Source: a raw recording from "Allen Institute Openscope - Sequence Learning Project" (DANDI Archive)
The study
Head-fixed mice on a running wheel passively watch three 2 s greyscale natural movie clips (A, B, C), in random order before and after training and in fixed A-B-C order during training, while a multi-plane two-photon microscope images four visual cortical areas at two depths each. It asks whether neurons come to predict a learned sequence, and whether this is common to several areas.

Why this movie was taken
It samples a training session with no earlier A-B-C training on record (repeats 342-352 of 500, 34 min in). Awake female mouse 687158, 127 days old, Cux2-CreERT2;Camk2a-tTA;Ai93(TITL-GCaMP6f); posteromedial visual cortex (PM), 273 µm deep. GCaMP6f in upper-layer excitatory neurons brightens when a cell fires. Left: fluorescence, fixed contrast. Right: same field as dF/F against each pixel's median in this clip, 0% black to +53% white, so only increases show. Flickering speckle is noise. Pixels 1.2 µm; 142 frames about 0.42 s apart, each averaging 4 raw frames; motion-corrected and smoothed. Clips run back to back: A at 0.8 s, B at 2.8 s, C at 4.8 s, then repeating about every 6 s. The mouse runs at varying speed (3 s means 2-20 cm/s) until about 30 s, then 0.

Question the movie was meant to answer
Which cells change fluorescence, when, and does this relate to clip identity, sequence position or running?

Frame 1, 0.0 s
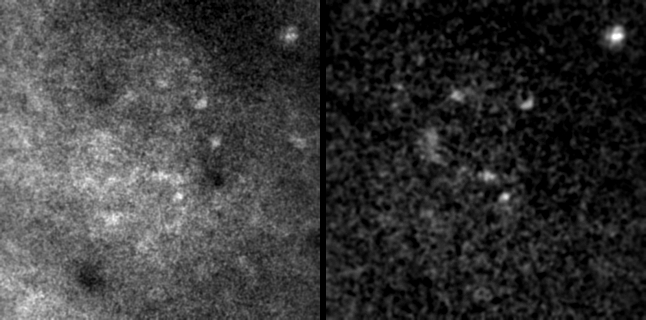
This is a thin sheet of upper-layer excitatory neurons in PM, a higher visual area that receives visual input from V1 and thalamus and is also influenced by locomotion and arousal. When one of these cells fires, calcium enters through voltage-gated channels, binds GCaMP6f and brightens the cell within a fraction of a second; pumps and buffers then clear it over roughly a second, so each flash reports a recent burst of spikes. The diffuse glow is mostly neuropil, the dendrites and axons of many labelled cells, and the dark unlabelled gaps are probably blood vessels. The experiment asks whether these cells follow clip content, place in the A-B-C order, or running, and whether repetition makes them anticipate.

At this moment clip C is ending and the mouse is in its running period. Activity is sparse: one cell at the edge of the field stands far above its own median, and about four compact somata or processes near the centre are moderately raised, beside a broader patch that is more likely neuropil. A faint ring near the bottom fits a soma with GCaMP excluded from its nucleus. Most of the tissue sits near baseline. One frame cannot separate a response to C from running-related or spontaneous firing.

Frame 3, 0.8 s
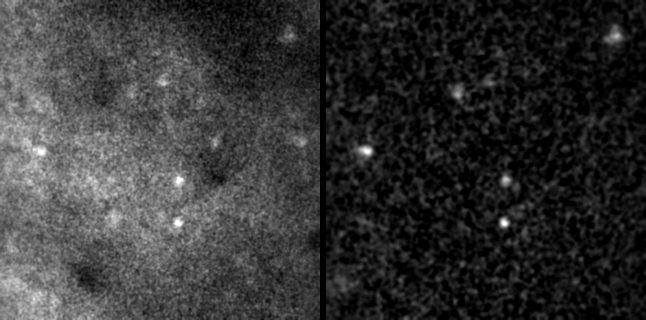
The active set in PM is turning over within a second, as different neurons fire brief bursts while others fall silent. The edge cell dims steadily, as expected when calcium is pumped out after firing slows. Two central cells lose about a third to a half of their signal by 0.4 s and most of it by 0.8 s, roughly the one-second clearance of GCaMP6f, and the broad neuropil patch fades too. Meanwhile a soma-sized source low in the central group switches on by 0.4 s and stays bright, suggesting continued spiking, while a cell above the group, already raised at 0.0 s, peaks at 0.4 s and then declines. By 0.8 s two more have lit up, one near the centre and one toward the opposite edge.

This staggered recruitment fits cells driven by different moments of a natural movie, but running or spontaneous firing could also produce it. The 0.4 s cell began during late C, before A; the last two appear right at the C-to-A change, too close to assign to either clip. One transition cannot show anticipation.

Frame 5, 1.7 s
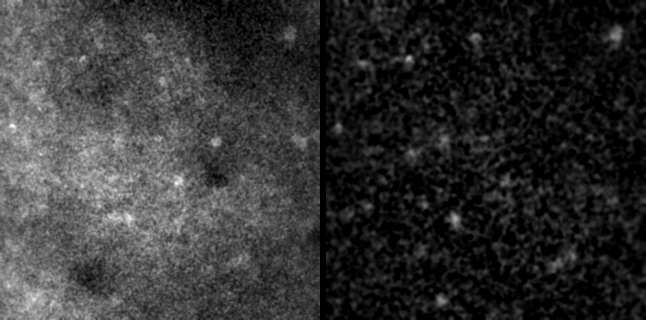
PM's active set has turned over almost completely in the first second of clip A. The soma-sized source low in the central group, bright since 0.4 s, loses most of its signal in one frame, so its firing has probably stopped. The cell toward the opposite edge fades over two frames, and its smaller central companions fade too. The persistent edge cell pauses briefly and then keeps dimming, having lost about half its signal in 1.7 s; that is slower than GCaMP6f clearance alone, so some low-rate firing probably continues.

By 1.3 s a cell beside the central group has switched on with a fainter, elongated neighbour, possibly its dendrite, and another lights near the bottom; both main sources last to 1.7 s. A third fades into a weak patch, while several small sources brighten on the far side of the field.

With onsets about half a second or more into A, these newcomers could be responding to its content, but running remains an alternative. If they are clip-driven, they should return when A repeats near 6.8 s.

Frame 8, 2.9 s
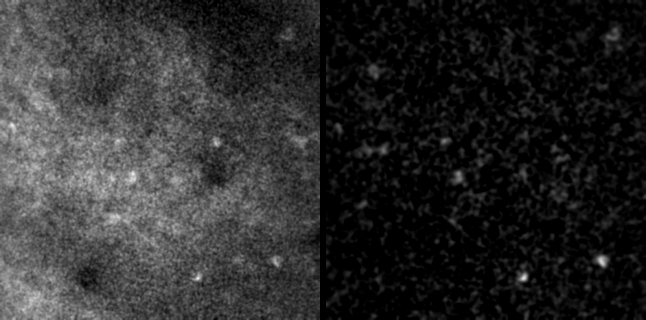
Late in clip A, PM passes activity to yet another small set of neurons. The cells active at 1.3-1.7 s have mostly faded by 2.1 s, when a compact source at the field margin exceeds the display limit and a central cell fires strongly. The central cell drops sharply by 2.5 s as its close neighbour brightens, along with a fainter ring-like soma near the top. The margin source holds through 2.5 s, then nearly vanishes in one frame; it may be a thin process, which clears calcium faster than a soma.

By 2.9 s two cells lower in the field dominate. One was already faintly rising at 2.5 s, before B began at 2.8 s, so B's content cannot have started it; the other appears too close to the change to assign. That early rise could be late-A, running-related or spontaneous firing, and does not establish anticipation. The persistent edge cell stays weakly raised from C through A into early B, arguing against strict selectivity for one clip. The late-A responders should return near 8 s if clip-driven.

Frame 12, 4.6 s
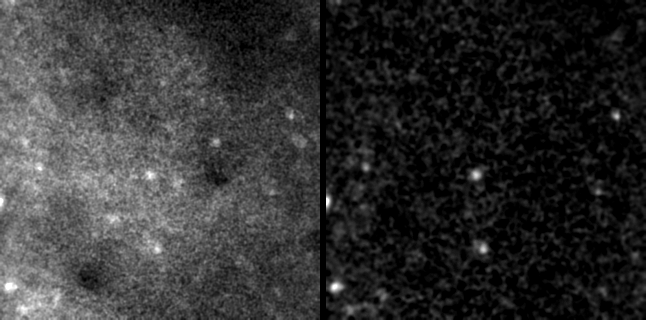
PM runs through another sparse sequence during clip B. Both cells prominent at 2.9 s fall to faint residuals by 3.4 s. Such rapid loss in soma-sized sources weakens my earlier case that the fast-fading margin source was a thin process; focus shifts during running could also contribute.

At 3.4 s an upper cell flashes for one frame, while another on the far side holds through 3.8 s before fading. A lower central cell responds modestly, goes quiet, then fires harder at 4.6 s, as if two moments of B drove it. After a lull at 3.8 s, a central cell switches on at 4.2 s and stays bright, while a margin source grows past the display limit and a corner cell, active since 3.8 s, intensifies.

These onsets fall 0.6-1.8 s into B, before C at 4.8 s, so B's content could explain them, but so could running or spontaneous firing. Clip-driven cells should return around 9.4-10.6 s.

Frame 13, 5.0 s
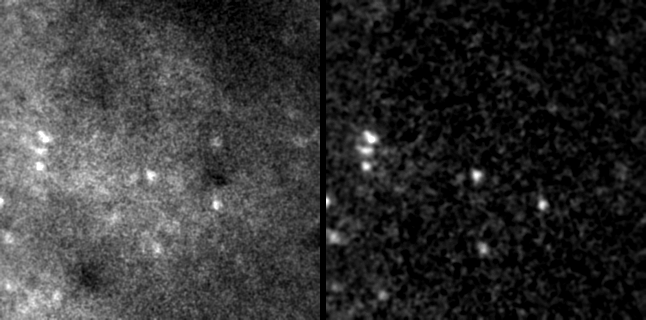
PM's active set is changing again around the B-to-C switch at 4.8 s, with some neurons falling silent, others joining and at least one firing straight through. Near the margin, a tight row of three sources lights up strongly. The lowest was already weakly active from 4.2 s, so C cannot have started its response, while the upper two have just come on. They lie about 15-20 µm apart. The middle one occupies the site of the cell that fired at 0.8 s without the uppermost, so these are probably separate neighbouring cells that share input at this moment, rather than parts of one cell.

Another neuron switches on just beyond the dark gap, and a dimmer one beside the margin. The central cell active since 4.2 s stays bright, so its firing probably continues across the change. The lower central cell partly decays, the margin source dims slightly, the corner cell loses about half its signal, and the far-side cell drops almost to baseline within one frame.

The new onsets could reflect late B, C's first moments or running. Sequence-locked responses should return near 11 s.

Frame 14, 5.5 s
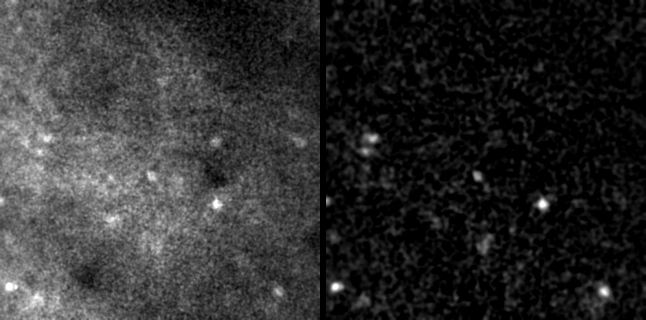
PM shifts its firing to another small set of neurons as clip C gets under way. The corner cell near the lower margin, which had lost half its signal at 5.0 s, jumps back to its earlier peak, so it has probably fired a second burst about a second after the first. A cell in the opposite lower part of the field rises from near baseline. The neuron beyond the dark gap, which came on around the B-to-C switch, brightens further, so it is probably still spiking.

The other cells are winding down. In the row of three, the lowest source falls to baseline while the upper two dim but remain visible, which again separates the lowest from its neighbours. The central cell active since 4.2 s is fading, and the lower central cell leaves only a diffuse patch.

The corner cell fires in both late B and early C, so it is not strictly tied to one clip. The new far-side onset comes 0.2-0.7 s into C, so C's content could drive it, but running still could too. A clip-driven response should recur near 11.5 s.

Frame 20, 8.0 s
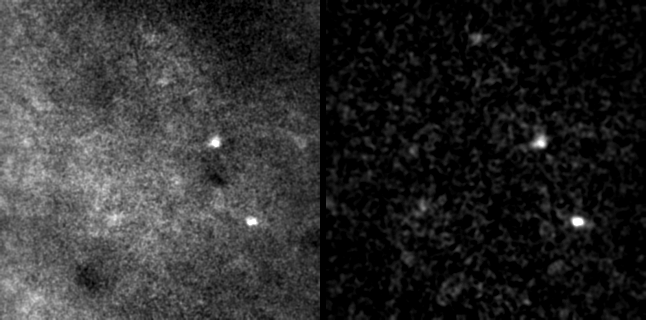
PM crosses from clip C into A's second pass with a brief lull, then a sharp restart. The cell beyond the centre and its far lower companion wind down by 6.3 s, while a source near the lower margin fires for one frame at 5.9 s. A central neuron then rises at 6.3 s and strengthens by 6.7 s, as does one at the far side, before A begins at about 6.8 s, so A cannot have started them. The central neuron is at the site that fired at 0.8 s, at the same C-to-A switch, so it may be sequence-locked; its far-side companion of 0.8 s does not return, and one repeat cannot establish anticipation.

By 7.2-7.6 s only modest sources remain. The strong responders of 1.3-1.7 s stay quiet, but a cell near the top that was weakly raised at 1.7 s lights again at 7.6 s, both times 0.8-0.9 s into A. At 8.0 s two neurons jump from baseline within one frame, probably firing bursts. Neither is the margin source of 2.1 s, which is still absent near its predicted return. A's content may therefore drive some cells and not others; running or spontaneous activity may contribute.

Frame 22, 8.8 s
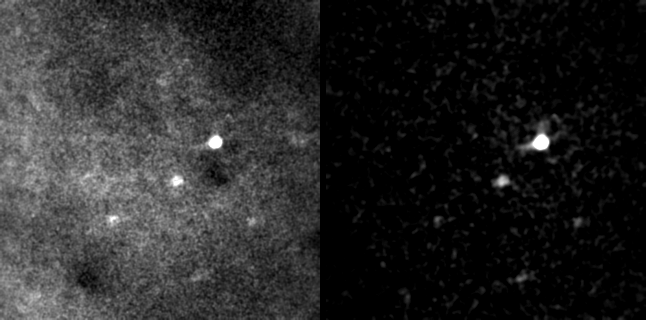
One PM neuron dominates the end of clip A with a strong, probably prolonged burst. The cell beside the dark gap exceeds the display limit by 8.4 s and stays there at 8.8 s. At 8.4 s thin processes radiate from its soma, probably its dendrites, filled with calcium as spikes spread back into them. By 8.8 s only the stubs nearest the soma remain. Thin branches clear calcium faster than a cell body, which fits this retreat, though a small focus shift during running could also hide them.

The other neuron that jumped at 8.0 s declines steadily to a trace, as after a brief burst. The central neuron of the 0.8 and 6.7 s C-to-A switches fires again at 8.8 s, now at A-to-B, so it is not tied to one switch.

The 2.1 s margin source is still missing. Of the two lower cells prominent at 2.9 s, one stays silent, but the other relights at the same site at about half its earlier strength, again at the A-to-B switch. The strong burst began 1.2 s into A, so A's content or running could drive it; its return near 14 s would favour A.

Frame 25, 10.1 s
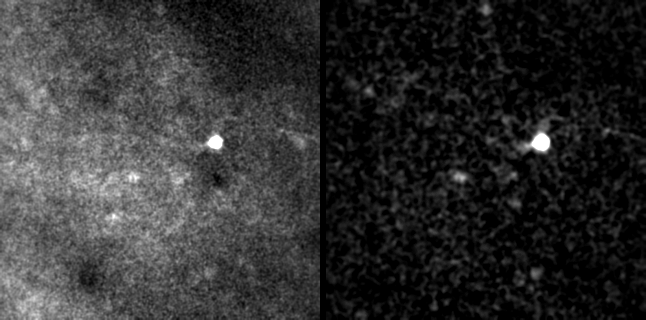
One PM neuron carries its burst from late A well into clip B, while the cells around it fire only briefly or weakly. The cell beside the dark gap stays above the display limit for at least 1.7 s, probably through repeated spiking, though saturation hides any slow decay. Its firing is therefore not confined to A. Its fine branches are visible again at 9.3 s, shrink by 9.7 s and partly return at 10.1 s, which weakens my simple clearance explanation.

The central neuron that came on at 8.8 s fades within about 0.8 s, briefly joined by a fainter neighbour. Another cell farther across the centre appears weakly at 9.7 s and strengthens by 10.1 s, well into B, so B could drive it.

At 10.1 s the whole field rises slightly and a thin process appears near the far margin. Neuropil activity could contribute, but the dark gap also changes outline, suggesting a focus shift. The upper-cell flash of 3.4 s does not clearly recur near 9.4 s, arguing against a reliable B response there.

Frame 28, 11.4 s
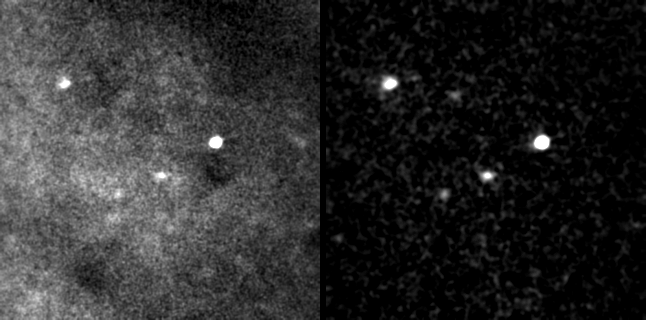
The neuron beside the dark gap keeps its calcium high across the B-to-C switch at 10.8 s while other PM cells exchange activity around it. Its soma has now been above the display limit for about 3 s, spanning parts of all three clips, so a simple one-clip code does not explain it. Its proximal branches, still visible at 10.5 s, fade by 11.4 s and the saturated part of its soma shrinks by about a third from its 10.1 s extent, so its calcium is probably starting to fall.

The central cell of 10.1 s goes quiet by 10.5 s, when a lower central neuron flashes and then decays. It lies some 45 µm or more from the cells that fired at 4.6 s, so it is not their return. The strong margin source of 4.6 s and the row of 5.0 s do not clearly return.

By 11.4 s two neurons fire strongly. The upper one was weakly active at 10.5 s, so C did not start it; the central one appears between 10.9 and 11.4 s, so C could drive it. The mouse has nearly stopped, averaging 2 cm/s from 9 to 12 s, so sustained running is unlikely to be what drives these cells, and the large burst itself began as the mouse slowed.

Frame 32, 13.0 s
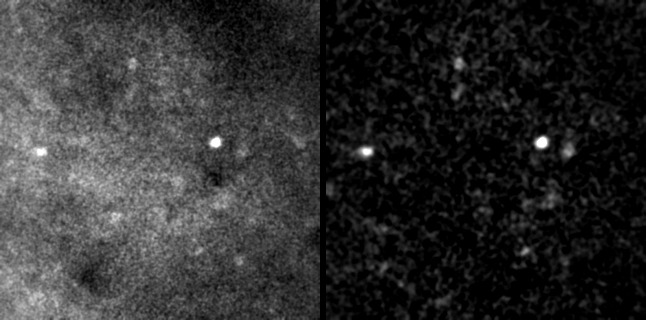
PM neurons end their mid-C bursts and a different cell fires across the switch back to A at 12.8 s. The upper and central neurons stay strong at 11.8 s, then both drop sharply by 12.2 s, probably because spiking stopped in each. A margin cell bright at 11.8 s is only faint by then.

Near that margin, a separate neuron begins faintly at 12.2 s, fires strongly by 12.6 s and holds at 13.0 s, so A cannot have started it. It lies at the site of the cell that lit at the C-to-A switch at 0.8 s, a possible sequence-related return, although it was nearly silent at the switch between and also fired at 5.0 s. A lower cell switches on at 12.2 s and fades by 13.0 s. Late C, running or spontaneous activity could drive either one; the early rise alone does not show anticipation.

The cell beside the dark gap has now exceeded the display limit for about 4.6 s, but its saturated core has shrunk to a third of its peak area, so its calcium is falling slowly. The central neuron of 0.8 and 6.7 s does not rise before A this time.

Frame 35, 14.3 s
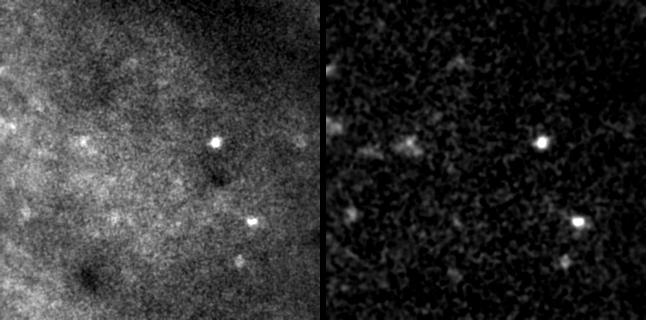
PM recruits another staggered set of neurons during clip A while one cell stays highly active. The upper cell, only faint at 13.0 s, jumps past the display limit by 13.5 s, dims by 13.9 s and nearly vanishes by 14.3 s, as expected after one brief burst. The margin cell that began in late C fades as a neighbour farther in rises, peaks at 13.9 s and decays to a diffuse patch. Two lower cells follow: one appears by 13.5 s and holds, and the other switches on at 13.9 s and strengthens by 14.3 s.

The brighter lower cell is the neuron that fired at 8.0 s, now again 1.1-1.5 s into A and just as strong. The small top cell of 7.6 s also returns, at 13.9 s, at nearly the same moment of A. Neither began before the clip. Two cells repeating one cycle apart favour drive by A's content or by place in the sequence over coincidence, though the mouse is running again and the fixed order cannot separate those two.

The cell beside the dark gap is still above the display limit after more than 6 s, but the saturated part of its soma has shrunk to about a quarter of its peak area, so its calcium keeps falling slowly. No fresh rise marks the matching phase of A clearly, and no radiating branches reappear.

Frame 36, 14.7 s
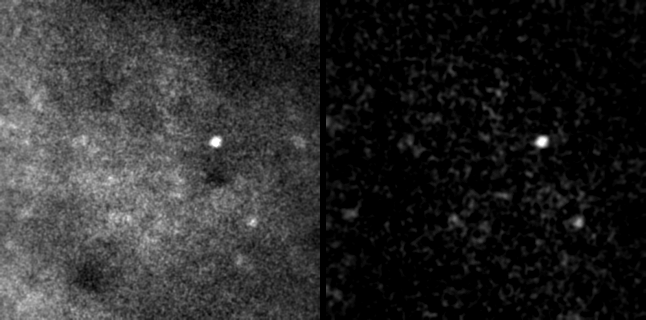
PM falls into a brief lull at the end of clip A, with most recently active neurons losing signal together just before B begins at 14.8 s. The brighter lower cell drops from near the display limit to a modest glow, its companion almost disappears, and the diffuse patch and weaker sources across the centre shrink. The pair's firing has probably stopped or slowed.

The field as a whole loses 2-3% of its fluorescence between 14.3 and 14.7 s, most along the margin near the diffuse patch, while the centre stays slightly above its usual level. Quieter neuropil would produce this as shared input wanes; a small focus shift in a running mouse is possible, but the tissue's fine structure looks no less like itself than in other frames.

The cell beside the dark gap is still above the display limit, but over a smaller area than a moment ago, consistent with a slow decline. A faint central source is too close to the noise to count as a response. No strong anticipatory onset precedes B, and the lower cell that fired at the A-to-B switch at 2.9 and 8.8 s is silent this time.

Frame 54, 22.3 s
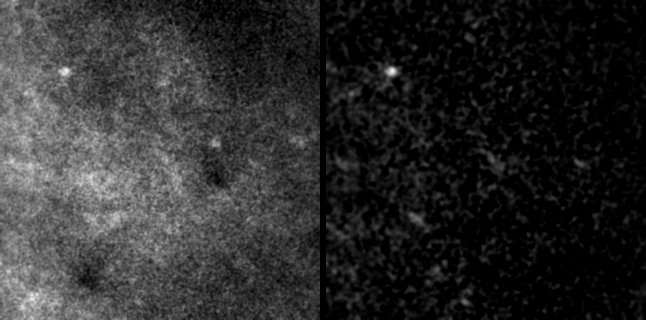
PM's longest burst finally winds down while other neurons take brief turns through B, C, A and B again. The cell beside the dark gap falls below saturation by 16.0 s and dims stepwise to near its median by 21.0 s. This decline is much slower than GCaMP6f clearance, so firing probably tapered rather than stopped. Its burst does not return around the matching part of A and early B, arguing against reliable sequence-locked drive.

A branching patch in the upper field and a margin source are active in mid-B. In early C, at 17.2 s, a central cell fires at the site that was active from 4.2 to 5.5 s, again near C's start, so it may prefer this part of the sequence. At 18.5 s several central sources rise together with a broader patch, just before A; they are not at the sites of the 0.0 s group, so shared neuropil or arousal is a better explanation than a repeat. An upper cell active during A persists weakly at 21.0 s, when much of the field dips by about 2%, possibly from focus or neuropil. The lower cell that fires at 8.0 and 14.3 s misses this A.

By 22.3 s a cell weakly active in late C fires strongly in late B, so it is not strictly tied to one clip.

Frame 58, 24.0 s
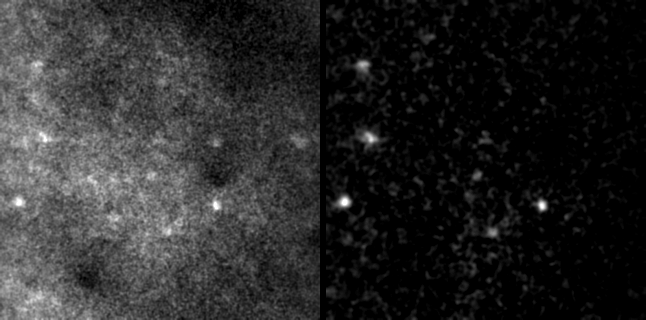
PM hands its activity from late B to a new set of neurons in C, and several of them have fired in C before. The late-B upper cell dims by 22.7 s and is gone by 23.1 s, as after a brief burst. A central neuron then fires strongly at 22.7 s, too near the 22.8 s switch to assign, and decays to a trace over the next two frames.

Early in C, the neuron below the central dark gap switches on at 23.1 s, holds through 23.6 s and strengthens by 24.0 s, so it is probably still spiking; the wider field dips by 2-3% at 23.6 s, which makes it look briefly dimmer than it is. This is the neuron that came on at the B-to-C switch at 5.0 s.

By 24.0 s three cells along one side have risen within one frame, the strongest at the margin. The middle one, with a diffuse halo, is the uppermost source of the row of 5.0 s, and the central cell of 5.0 and 17.2 s is rising again too. So three sites active early in C at 5.0 s are active in C here. That favours clip- or sequence-related drive, though all three fell short of this at 11 s and only the central one fired at 17 s, so the response is unreliable, and running remains high in both episodes.

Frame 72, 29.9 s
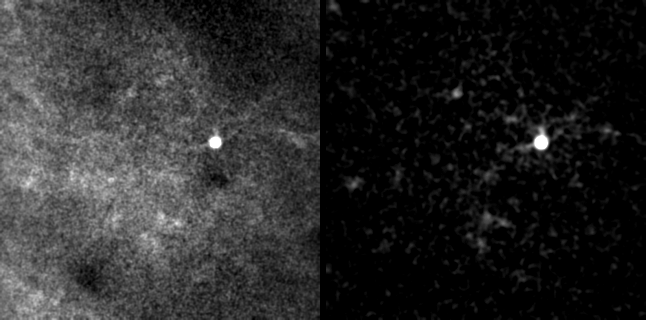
PM's gap cell fires a second strong burst after several seconds of sparse, brief activity in other neurons. The late-C side group and the neuron below the gap fade to traces by 24.8 s, as A begins. In A, the lower far-side cell of 8.0 and 14.3 s exceeds the display limit at 26.1 s, its third strong response 1.2-1.5 s into A, and the top cell of 7.6 and 13.9 s returns at 25.7 s. The cell below the first strengthens by 26.9 s, and at that moment, as A gives way to B, the small lower cell of 2.9 and 8.8 s lights again. These repeats make clip- or sequence-locked drive likely in these cells, though each has missed some cycles.

In mid-B two cells near one margin fire from 28.2 s, one of them past the display limit at 28.6 s, before C begins at 28.8 s. The second is the lowest of the row of three, which had also fired in late B at 4.2-5.0 s.

By 29.9 s the gap cell is saturated, with branches radiating from its soma, probably dendrites carrying back-propagating spikes. It is the same neuron, yet this burst starts about 0.6 s into C, whereas the earlier one began in A, weakening a fixed clip or sequence code. Both bursts began as the mouse slowed, so a change in behavioural state could contribute.

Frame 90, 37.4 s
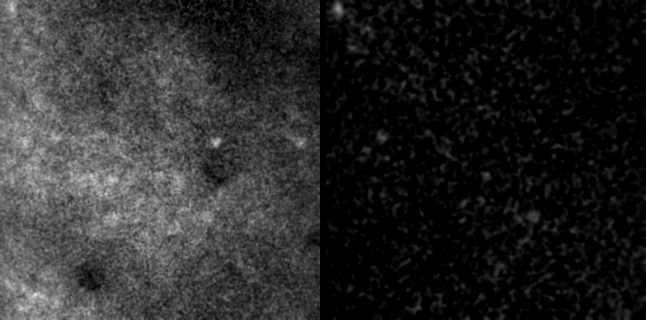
PM's gap cell winds down its second burst over about 6 s while the mouse stands still, so running is not needed to sustain this cell's calcium. Its saturated signal is broadest at 30.3 s, shrinks from 31.1 s as the branches fade, is modest by 34.9 s and lost in the noise by 37.4 s. As after the first burst, this outlasts GCaMP6f clearance, so firing probably tapered. The decline spans clip boundaries, which again argues against a one-clip code.

Other cells keep firing sparsely at rest, some at phases seen earlier. The two cells that fired together at 0.4 s, an upper one and one low in the central group, peak again at 30.3-30.7 s, at the same C-to-A switch. The small lower cell of the A-to-B switch fires at 32.8 s as strongly as at 2.9 s, and began about 0.4 s before B on both occasions, so late A or anticipation, not B, must start it. Early in B, at 33.2 s, a central cell and a margin cell rise modestly. A lower central neuron then fires past the display limit at 34.1 s, well inside B, and is already decaying when C begins at 34.8 s, leaving a faint ring at 36.2 s. A corner cell active in C stays weakly raised into A, when most of the field is quiet.

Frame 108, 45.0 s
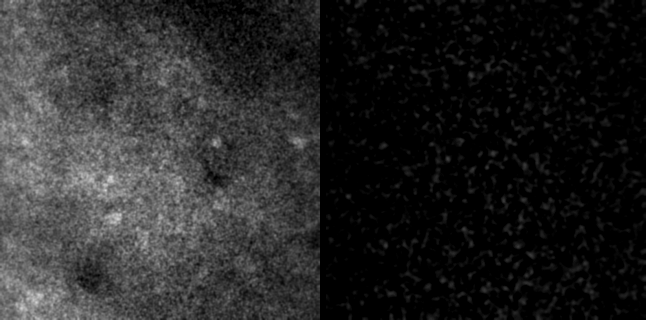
PM goes from a few brief responses to near silence, then a small response late in A, as the mouse stays still. A lower soma begins to brighten at 38.3 s, before B, and fires strongly at 38.7 s, so B did not start it. Its signal is nearly gone by 40.0 s, as after a short burst. It does not reappear at 45.0 s, close to the same phase one cycle later, although a very brief response could be missed.

In B, a central source fires strongly at 39.5 s, 0.7 s after the switch, and at 40.0 s two weaker ones lie below it. The central source, one of the two below and the margin cell, weakly, were all active in the previous B at 33.2-34.1 s, one cycle earlier. Since the mouse is stationary, running is not needed, and B-related drive is likely, though a small focus shift may exaggerate the 40.0 s frame.

From 41.2 to 43.8 s only faint sources remain. At 44.2 s an upper cell and a lower far-side cell light together 1.4 s into A, and both are gone by 45.0 s; the upper one had fired at this moment of A at 26.5 s. The gap cell stays near its median, so B and C passing by do not restart it. Lower arousal at rest could explain the quiet, but so could chance in such sparse firing.

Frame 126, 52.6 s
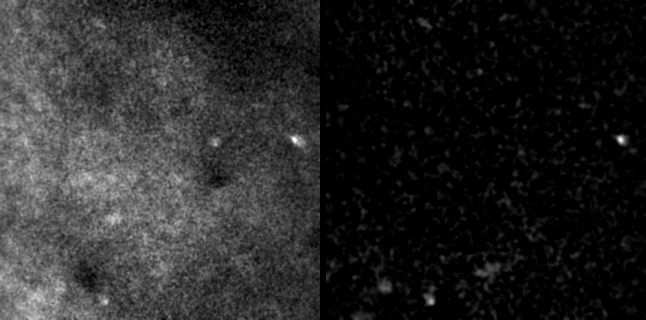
PM becomes more active again while the mouse is stationary, and several neurons repeat from one cycle to the next. At 45.4 s, 0.2-0.6 s into B, the margin cell jumps past the display limit as a broad central soma lights. It stays raised until about 47 s, joined at 46.3 s by a top cell and, weakly, a soma near the bottom. The field is almost silent early in A, apart from the central soma. Late in A, at 50.1-50.5 s, the upper cell and the lower far-side cell of 44.2 s light again, 1.3-1.7 s into the clip both times.

At 50.9 s, just as B begins, the margin cell fires once more, exceeds the display limit by 51.3 s and remains strong at 52.6 s. The top cell relights by 51.7 s and the bottom soma by 52.2 s, each at its earlier location.

The margin cell has now risen in four consecutive B clips at rest (33.2, 40.0, 45.4 and 50.9 s), but in none of the five while the mouse ran. B-related drive that depends on behavioural state fits this well; running is clearly not needed. Its rise follows B's start at 45.4 s, so it does not look anticipatory. Stillness alone does not explain the earlier quiet.

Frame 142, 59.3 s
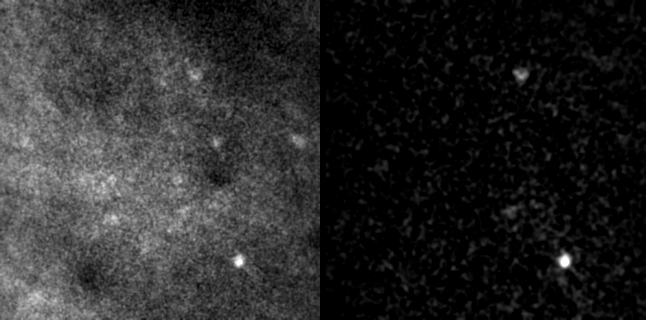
PM's B-related group largely fails its next test, so the drive is unreliable rather than absent. The margin cell, bottom soma and top source are back near baseline by 53.9 s, mid-C. After four B clips in a row, the margin cell does not relight between 57.2 and 58.5 s, and neither does the bottom soma; only the top source rises weakly at 58.5 s, at its usual phase. The margin cell's resting fluorescence is still visible, so loss of focus is an unlikely explanation. In V1, too, neurons respond to repeated movie clips in episodes precise in time but variable in strength from trial to trial (PMC8397750).

A cell near the top edge fires in C at 53.9 s, with a short process that is probably a dendrite, and is silent by 54.7 s; it also fired in A at 31-32 s, so it is not tied to C. In A, a far-side cell lights at 55.5 s and one at the lower margin fires strongly at 56.4 s, then B passes almost quietly. At 59.3 s a lower far-side cell exceeds the display limit and an upper cell rises moderately, both absent at 58.9 s when C begins. C could drive them, but the lower cell fired in A at 13.5-14.3 s. The mouse is still, so running is not required.

